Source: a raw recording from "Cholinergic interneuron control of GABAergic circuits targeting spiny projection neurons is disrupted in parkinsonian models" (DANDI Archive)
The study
The authors ask how striatal cholinergic interneurons act on the GABAergic circuits that target spiny projection neurons, and compare healthy mice with mouse models of Parkinson's disease.

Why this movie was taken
It is one of many repeated trials, from control and model mice, imaging electrically evoked acetylcholine release; it was not chosen for what it shows. This is a control male C57BL/6 mouse (mouse 3, slice 2, field 6, trial 3), striatum in a live 280 µm sagittal slice. No drug is named for this trial. Two-photon imaging (920 nm) of GRAB-ACh3.0, a membrane sensor that brightens when it binds extracellular acetylcholine. Left: fluorescence, fixed contrast. Right: dF/F against the 3 s before the pulse, -20% (black) to +150% (white). The clip runs 0 to 7.398 s, 145 frames, about 0.05 s apart; one pulse is logged at 4.95 s, from a bipolar electrode outside the field. The scanned disc is 50 µm across (0.13 µm pixels before 3x enlargement); black corners and central dot are unscanned. Fine flicker is photon noise. Frames are smoothed in space and over 3 frames in time, which blurs onset; motion and bleaching are uncorrected. No structures are labelled.

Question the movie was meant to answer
Does the sensor signal change around a single electrical pulse in control striatum and, if so, when, where and by how much?

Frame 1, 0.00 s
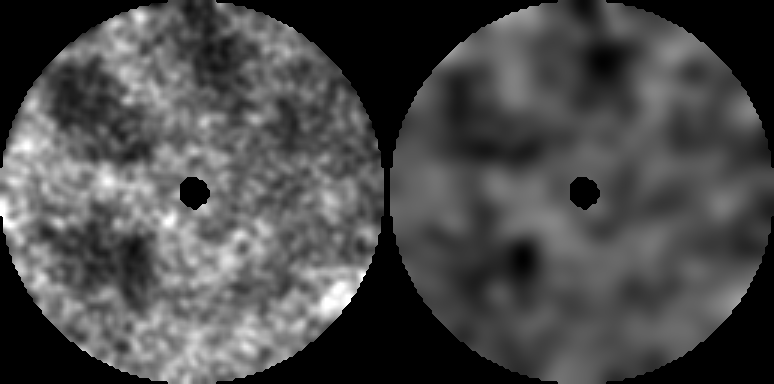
Cholinergic interneurons supply most of the acetylcholine in this patch of striatum. They are only a percent or two of striatal neurons, but their axons branch so densely that almost every point in the neuropil lies near a release site. In slices they often fire spontaneously, and acetylcholinesterase clears what they release within a fraction of a second or so. Acetylcholine acts on nicotinic receptors on GABAergic interneurons and dopamine axons, and on muscarinic receptors on spiny projection neurons and on the cholinergic terminals themselves, where it restrains further release. The single pulse will test how much acetylcholine a nearly synchronous volley releases, and how fast it is cleared.

No pulse has been given yet. GRAB-ACh3.0 lights a fine mesh of membrane, probably packed dendrites and axons, around dim patches roughly 10-15 µm wide. Those patches are probably cell bodies, mostly spiny neurons, whose interiors lack membrane sensor, though a vessel or fibre bundle could look similar.

The dF/F map is mid-grey across most of the neuropil, above the dark grey that marks zero, so the sensor starts brighter than its later pre-pulse average. That could be ambient acetylcholine from spontaneous firing, or bleaching as scanning begins; one frame cannot separate them.

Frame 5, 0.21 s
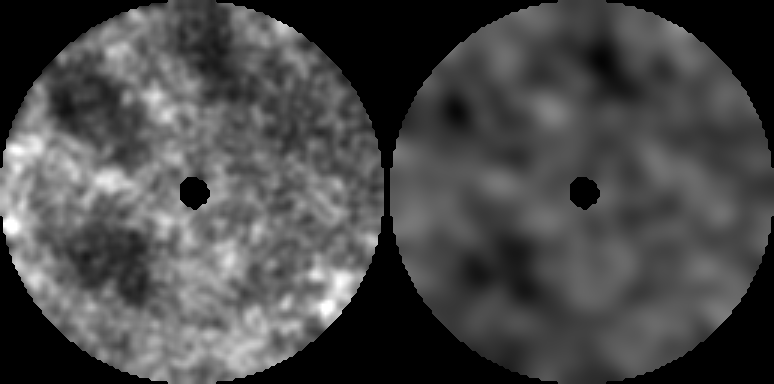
The cholinergic axons have not been stimulated yet, and the sensor changes little over these 0.2 s. GRAB-ACh3.0 stays about 30% above its later pre-pulse level across most of the neuropil, slipping by only a couple of percent. A slow, tissue-wide offset fits bleaching, a focus still settling, or a gradual fall in ambient acetylcholine. A single spontaneous burst just before the scan is a poor explanation: in other trials of this study, acetylcholine evoked by one pulse leaves the sensor half as bright within 0.15-0.2 s of its peak, whereas this excess has hardly moved. Release would have to have been prolonged.

Small patches brighten and dim in the dF/F map, including one between the dim, soma-like areas, but they are no larger than the mottling elsewhere, and the averaging over three frames can make noise linger. They are not evidence of release at single sites. The soma-like areas keep their places, so the tissue is holding still enough to compare the same membrane before and after the pulse.

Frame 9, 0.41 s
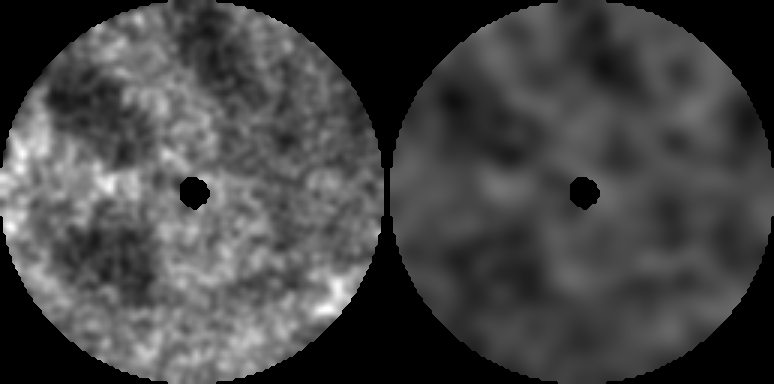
The cholinergic axons are still unstimulated, and the neuropil shows no discrete release event, but a steady fall is now under way. GRAB-ACh3.0 drops from about 31% to 26% above its later pre-pulse level across the field. Falling ambient acetylcholine, bleaching and a settling focus all still fit; unbinding after one earlier burst should be faster than this.

The excess is uneven: averaged over the interval it is roughly 18% over the three dim, soma-like areas and 31% in the brighter neuropil. That pattern suggests the extra light comes mainly from sensor-bearing membrane, with cell interiors adding background that does not follow it. It does not single out acetylcholine, because bleaching of the membrane sensor, or any change in how strongly it is excited, would look alike over such a background. A faint elongated band in the neuropil breaks up within about 0.1 s, no stronger than other mottling, so it is not evidence of release along an axon.

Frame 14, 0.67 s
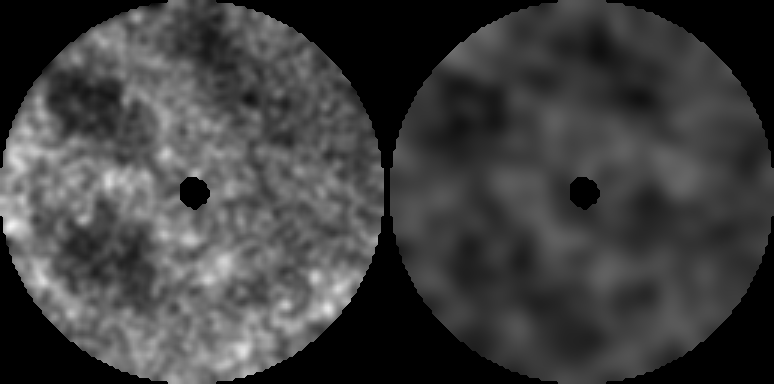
The cholinergic axons have still not been stimulated, and the neuropil keeps falling toward its later pre-pulse level, from about 26% to 20% above it, with no abrupt step. If the interneurons are firing at the few spikes per second often seen in slices, each would fire about once in this interval. Out-of-step spikes from many overlapping axons, read by a sensor that holds acetylcholine for a few tenths of a second, would blend into a smooth tone, so the absence of discrete flashes does not mean the cells are silent.

Averaged over the interval, the excess GRAB-ACh3.0 signal is still lower over the three soma-like areas (about 18%) than in the neuropil (about 25%), although in any one frame the noise over these dim cells can hide the difference. The membrane-weighted pattern therefore holds, but bleaching of membrane sensor would produce it as readily as falling acetylcholine. A neuropil patch beyond the unscanned centre brightens over about 0.1 s, but it matches the surrounding mottling and is not evidence of local release.

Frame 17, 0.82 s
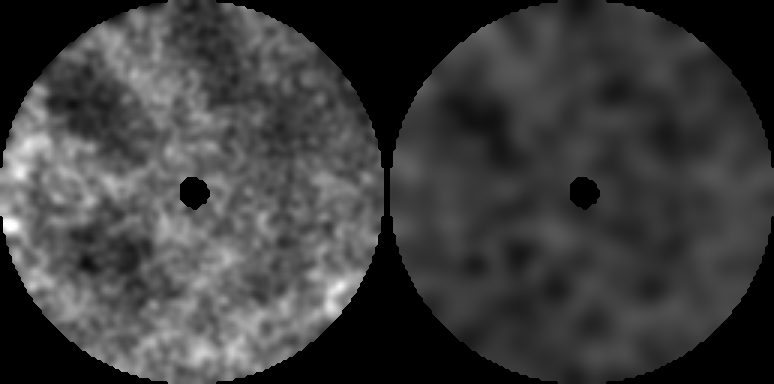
The cholinergic axons are still unstimulated, and the neuropil shows no release event. GRAB-ACh3.0 slips from about 20% to 18% above its later pre-pulse level in 0.15 s, close to the pace of the preceding interval, so the fall continues without a pause. Whatever drives it, whether bleaching, settling focus or a falling acetylcholine tone, is acting smoothly over seconds rather than in steps.

The neuropil patch that brightened beyond the unscanned centre by 0.67 s fades over the next 0.1-0.15 s. It rises and falls symmetrically over two or three frames, which is what the averaging makes of one noisy scan, whereas evoked acetylcholine in other trials of this study rises fast and decays with a tail of about half a second. Noise remains the better reading of this patch, and that asymmetry is a useful test for the evoked response.

The soma-like areas together remain dimmer in excess than the neuropil, roughly 12% against 19%, so the membrane-weighted pattern persists.

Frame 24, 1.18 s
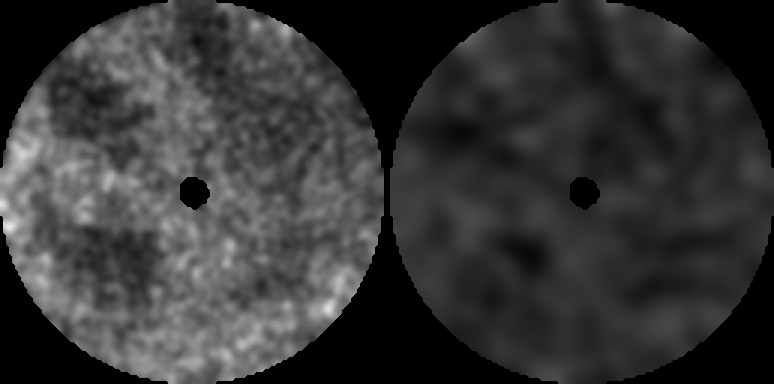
The cholinergic axons are still unstimulated, and the neuropil continues its smooth slide toward the later pre-pulse level. GRAB-ACh3.0 dims across the field from about 18% to 9% above that level. A decline this broad fits bleaching of sensor in the membrane, a settling focus, or ambient acetylcholine falling together over many overlapping axons. If it flattens before the pulse, it was a settling process; if it runs on below zero, steady bleaching becomes more likely.

Two neuropil patches a few micrometres wide stand out beyond the unscanned centre at 1.03-1.08 s, more clearly than earlier mottling, then largely fade by 1.18 s. Spontaneous release cannot be excluded, but they rise as gradually as they fall, as one or two noisy scans spread by the three-frame averaging would, rather than jumping up and trailing off as evoked acetylcholine does.

The excess over the soma-like areas is about 6%, against 13% in the neuropil, so the two fall together and the light being lost still comes mainly from membrane.

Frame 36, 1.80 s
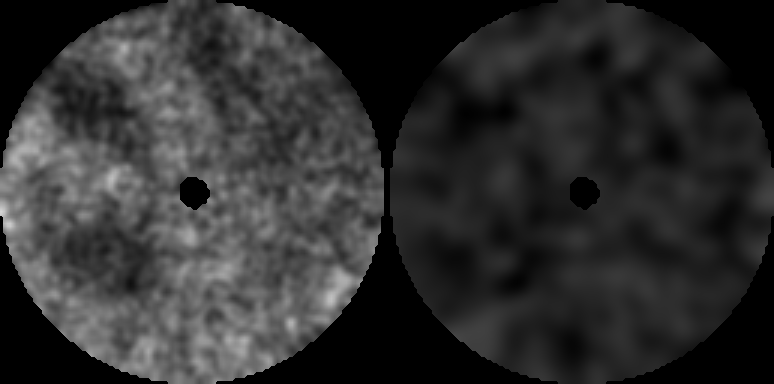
The cholinergic axons are still unstimulated, and the neuropil has almost finished settling. GRAB-ACh3.0 falls from about 9% to 2% above its later pre-pulse level, more slowly than before. The baseline window opens only at about 1.95 s, so steady bleaching through that window should leave the sensor further above its average now. Being near zero already suggests that the fall is slowing, as expected if ambient acetylcholine reaches a balance between spontaneous release and acetylcholinesterase, if the focus comes to rest, or if an easily bleached fraction of sensor is used up. Other control fields in this study start only 5-8% above baseline, so the bleaching usual at the start of a scan would not by itself account for a fall of about a third.

A short streak of neuropil at the field's edge brightens at 1.49 s and has largely faded 0.1 s later, with the symmetric rise and fall of averaged noise. The soma-like areas stay in place, and their ragged, shifting outlines look like noise. Their small remaining excess, about 2% against 6-7% in the neuropil, still fits a change carried by membrane.

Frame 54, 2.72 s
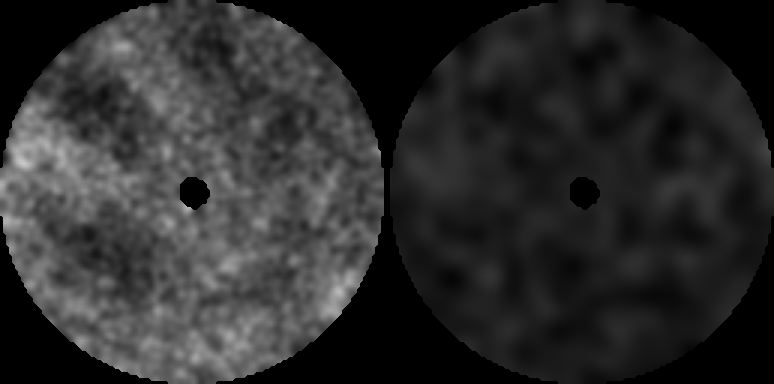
The cholinergic axons are still unstimulated, and the neuropil has reached a nearly steady state. GRAB-ACh3.0 eases from about 2% above to 1% below its pre-pulse average, with no obvious slope across the field. The interval now lies mostly inside the baseline window, so values near zero are partly built in; the flatness is the informative part. It favours a settling process that has largely ended over steady fast bleaching, though slow bleaching could hide in the noise. Steady ambient acetylcholine, with spontaneous release matched by acetylcholinesterase, would look like this, but so would very little acetylcholine, because dF/F does not give its absolute level.

A neuropil patch beyond the unscanned centre brightens at 2.11 s and is gone by 2.26 s, with no decaying tail, so it is probably noise. The three soma-like areas hold their places. A fainter dim area to their right also persists when the interval is averaged, so it is real tissue structure, though it could be a cell body slightly out of focus or simply membrane-poor neuropil.

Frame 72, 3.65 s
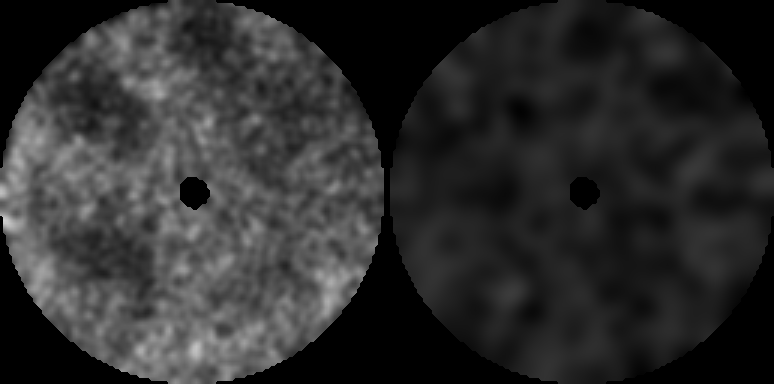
The cholinergic axons are still unstimulated, and the neuropil holds its steady state: GRAB-ACh3.0 stays within about 2% of its pre-pulse average from 2.72 to 3.65 s, with no lasting field-wide rise or dip. The interneurons feeding this patch therefore show no sign of a strong shared burst, which should jump up and trail off over about half a second, or of a strong shared pause. Out-of-step firing balanced by acetylcholinesterase still fits, as does near silence. With no large release in the seconds just seen, the terminals probably meet the pulse with their vesicle supply and muscarinic restraint near resting levels, though the sensor reports neither directly.

Small patches beside the unscanned centre and near the field's edge keep changing place without growing or spreading, so none is a convincing release event. The three soma-like areas hold position. The fainter dim area to their right stays in place when frames are averaged, and only its outline flickers; a cell body there is possible but not established.

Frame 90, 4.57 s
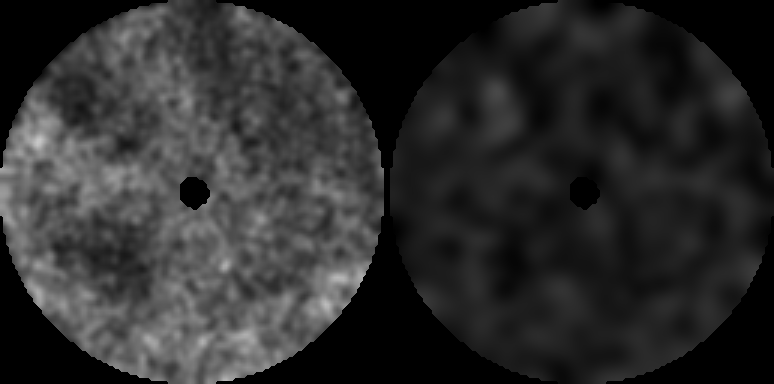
The cholinergic axons are still unstimulated, and the neuropil keeps its steady state: GRAB-ACh3.0 stays near zero in the dF/F map from 3.65 to 4.57 s, with no shared rise or dip. Any downward drift is only a few tenths of a percent per second, as slow bleaching could produce, and is within the flicker. Ambient acetylcholine therefore shows no detectable trend in the last second seen before the pulse, so a sharp, field-wide change soon after 4.95 s, in either direction, could not be put down to baseline drift.

At 4.57 s a patch a few micrometres wide brightens over the inner side of the upper-left soma-like area, making that dim area look smaller. Acetylcholine reaching membrane around the cell is possible, but where baseline fluorescence is low, photon noise gives larger dF/F swings, so noise is likelier; evoked acetylcholine in other trials of this study takes 0.15-0.2 s to fall by half and longer to clear. The other soma-like areas hold their places.

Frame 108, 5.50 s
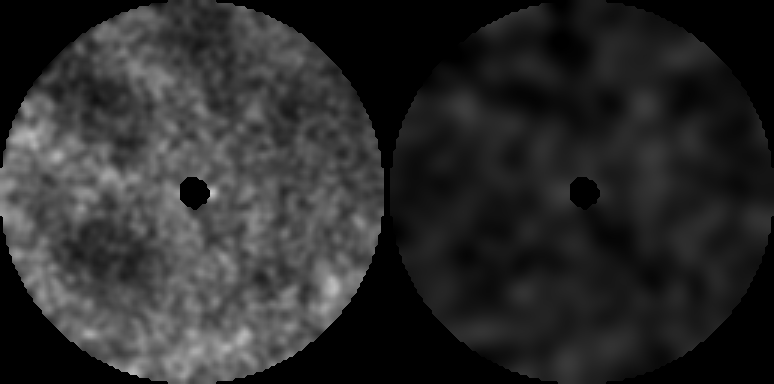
The logged pulse has passed, yet the neuropil shows no detectable acetylcholine response. GRAB-ACh3.0 stays within about half a percent of zero from 5.03 to 5.24 s, with no field-wide rise and no spreading local one, then eases to about 2% below by 5.50 s, only just beyond the earlier flicker. In four other control trials of this study the field brightens by 12-66%, peaks within about 0.1 s of the logged pulse and falls by half in another 0.15-0.2 s, so the averaging here should not hide even a field-wide rise of a few percent.

Perhaps the pulse failed to recruit the axons supplying this patch, their terminals released too little to rise above the noise, or the pulse was not delivered. Poorly responsive sensor, or sensor already largely occupied by ambient acetylcholine, also remains possible, though a field in another slice from this mouse responded strongly. Absence of signal therefore does not show that these terminals cannot release.

The patch near the upper-left soma-like area at 4.57 s has gone by 4.73 s, supporting noise. Later small bright patches shift like the pre-pulse mottling. The late dip is too small and too recent to read as a pause in cholinergic firing.

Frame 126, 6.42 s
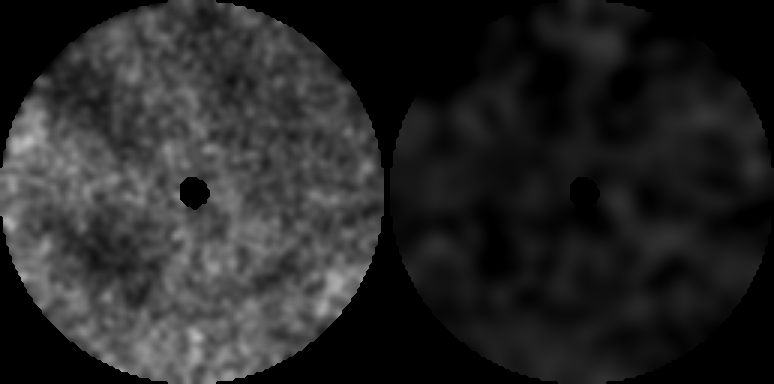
The neuropil still shows no acetylcholine rise 0.7 to 1.5 s after the logged pulse, which makes a delayed or slowly building release unlikely as well. Instead the sensor now loses light across the whole field: GRAB-ACh3.0 falls from about 2% below its pre-pulse level at 5.50 s to 7% below at 6.42 s.

This decline is new. The signal was almost flat for more than two seconds before the pulse and bends downward shortly after it, between about 5.1 and 5.4 s. Steady bleaching should not switch on so late, and other control fields in this study settle only 2-3% below baseline after the pulse. A fall in ambient acetylcholine, if the pulse suppressed cholinergic firing, could look like this, but so could a change in illumination or a small focus shift, and the timing in one trial may be coincidence. The soma-like areas darken at least as much as the neuropil, unlike in the early fall, which hints at a loss affecting all the light. In behaving animals pauses last about 0.2-1 s [PMC12711930] and should recover as firing resumes, so the last second may help.

The darkest patches at 6.42 s lie near the upper-left soma-like area and along the adjoining rim, where low baseline light exaggerates dF/F; they are not convincing evidence of local acetylcholine loss.

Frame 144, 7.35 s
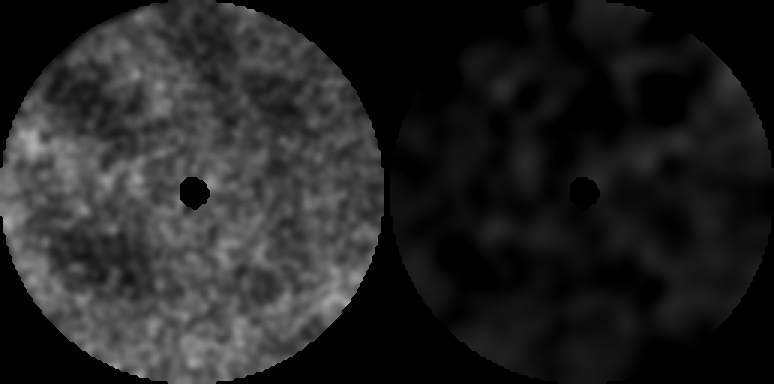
The neuropil ends the recording without a detectable acetylcholine rise, now followed to 2.4 s after the logged pulse. GRAB-ACh3.0 keeps falling across the field, from about 7% to 11% below its pre-pulse level between 6.42 and 7.35 s, with no recovery. Pauses in cholinergic firing described in behaving animals last about 0.2-1 s [PMC12711930], so an unreversed fall lasting about two seconds is not what a single pause predicts, though a more lasting fall in ambient acetylcholine remains possible. Nothing else fits cleanly: bleaching should not have started late, and the soma-like areas keep their places and contrast, which gives no sign of a large focus shift. A drop in illumination would darken all structures alike, and the neuropil and soma-like areas have indeed fallen by similar fractions.

The fainter dim area at the upper right darkens at 7.35 s but had little contrast at 7.19 s, so it is not evidence of local acetylcholine loss. Brief bright patches again vanish without a decaying tail.

In this trial, then, any evoked release here was too small to rise above the flicker. Failed axon recruitment, an undelivered pulse, weak release and unresponsive or already occupied sensor cannot be separated; a response in another trial of this field would show that the sensor and axons work.

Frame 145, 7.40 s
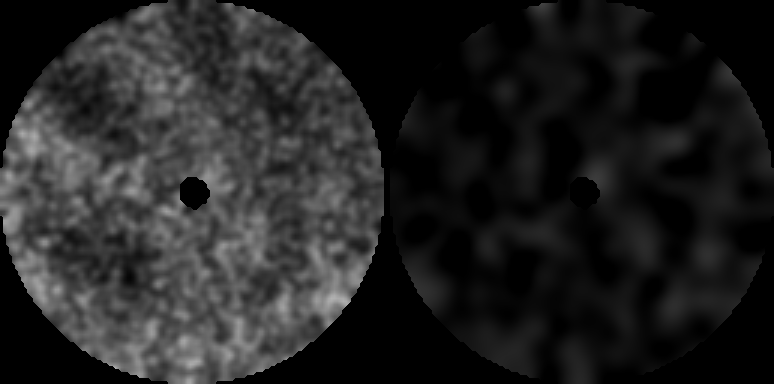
The neuropil changes little in this last 0.05 s: GRAB-ACh3.0 is about 12% below its pre-pulse level on average across the field, with no late rise in acetylcholine and no recovery. The mottling is coarser, probably because the final frame has fewer neighbours to average with, so its small bright and dark patches are not release or loss at single sites. The faint dim area at the upper right stays dark, but the two frames share data through the averaging, so this adds little support for a real local fall.

For this trial the answer is therefore no detectable rise at any place or time around the logged pulse, followed by a broad decline that began soon after it and whose cause, fading acetylcholine tone or an optical change, the movie cannot settle. That does not show that control striatal terminals fail to release acetylcholine, because neither axon recruitment nor sensor responsiveness was confirmed in this field.

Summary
Cholinergic interneurons release acetylcholine from densely branching axons, and acetylcholinesterase clears it. Here GRAB-ACh3.0, on membranes in the neuropil, reports the acetylcholine left outside cells. Dim patches about 10 µm wide are probably cell bodies.

At 0 s the sensor was about a third brighter than its later pre-pulse level. It fell smoothly to about 20% above by 0.67 s, 9% by 1.18 s and near zero by about 2 s. Bleaching, settling focus or falling ambient acetylcholine could each contribute.

From about 2.4 s to the pulse the neuropil held within about 2% of baseline, so spontaneous release and breakdown may have been balanced, although near silence would look the same. After the pulse logged at 4.95 s, no rise appeared. Instead the sensor began to decline between about 5.1 and 5.4 s, reaching 7% below baseline at 6.42 s and 12% below at 7.40 s, without recovery. Small bright patches rose and fell symmetrically, like averaged noise.

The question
The movie answers it for this trial: no increase is linked to the pulse at any time or place. In the first 0.2 s after the pulse the field mean changed by about 0.1%, against a chance spread of about 0.6%, so a field-wide rise of 2-3% should have shown. A rise confined to a few micrometres would need to exceed roughly 15%. In four other control trials of this study, one from another slice of this mouse, the same pulse raised the field by 12-66%, peaked within about 0.1 s and fell by half in 0.15-0.2 s. This trial is therefore a non-responding field, not what control striatum usually does. The change that does follow the pulse is a slow, broad fall of about 12% over 2.4 s. Axon recruitment, pulse delivery and sensor responsiveness were not confirmed here.

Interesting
First, the early fall is unusual: other control fields start only 5-8% above baseline. It is also too slow to be one burst, or a mistimed pulse, clearing, since evoked acetylcholine is nearly gone within about half a second. That it happened is certain; its cause is not. Compare no-pulse trials, a non-binding mutant sensor, and scopolamine, which blocks this muscarinic-based sensor.

Second, the signal turns downward just after the pulse. Steady bleaching should not start late, and other fields settle only 2-3% below baseline. The pulse may have lowered ambient acetylcholine, but the fall outlasts reported pauses of about 0.2-1 s [PMC12711930] and darkens somata and neuropil alike, so an optical change is at least as likely. Interleave no-pulse trials in this field and image an inert red marker alongside.

Third, the missing response could reflect failed recruitment, muscarinic restraint of the terminals, or sensor already occupied. I am confident that no sizeable rise occurred, not why. Repeat this field with stronger pulses, then apply acetylcholine to test the sensor. Blocking the autoreceptors needs an M2/M4 antagonist that spares the M3-based sensor.

Fourth, the early excess was about half as large over the soma-like areas (18% against 36% at the start), which suggests that the changing light came from neuropil membrane over a less responsive background. My confidence is moderate for the pattern and low for its cause. Average many trials within neuropil and soma regions, and confirm the somata with a cell-filling red marker.

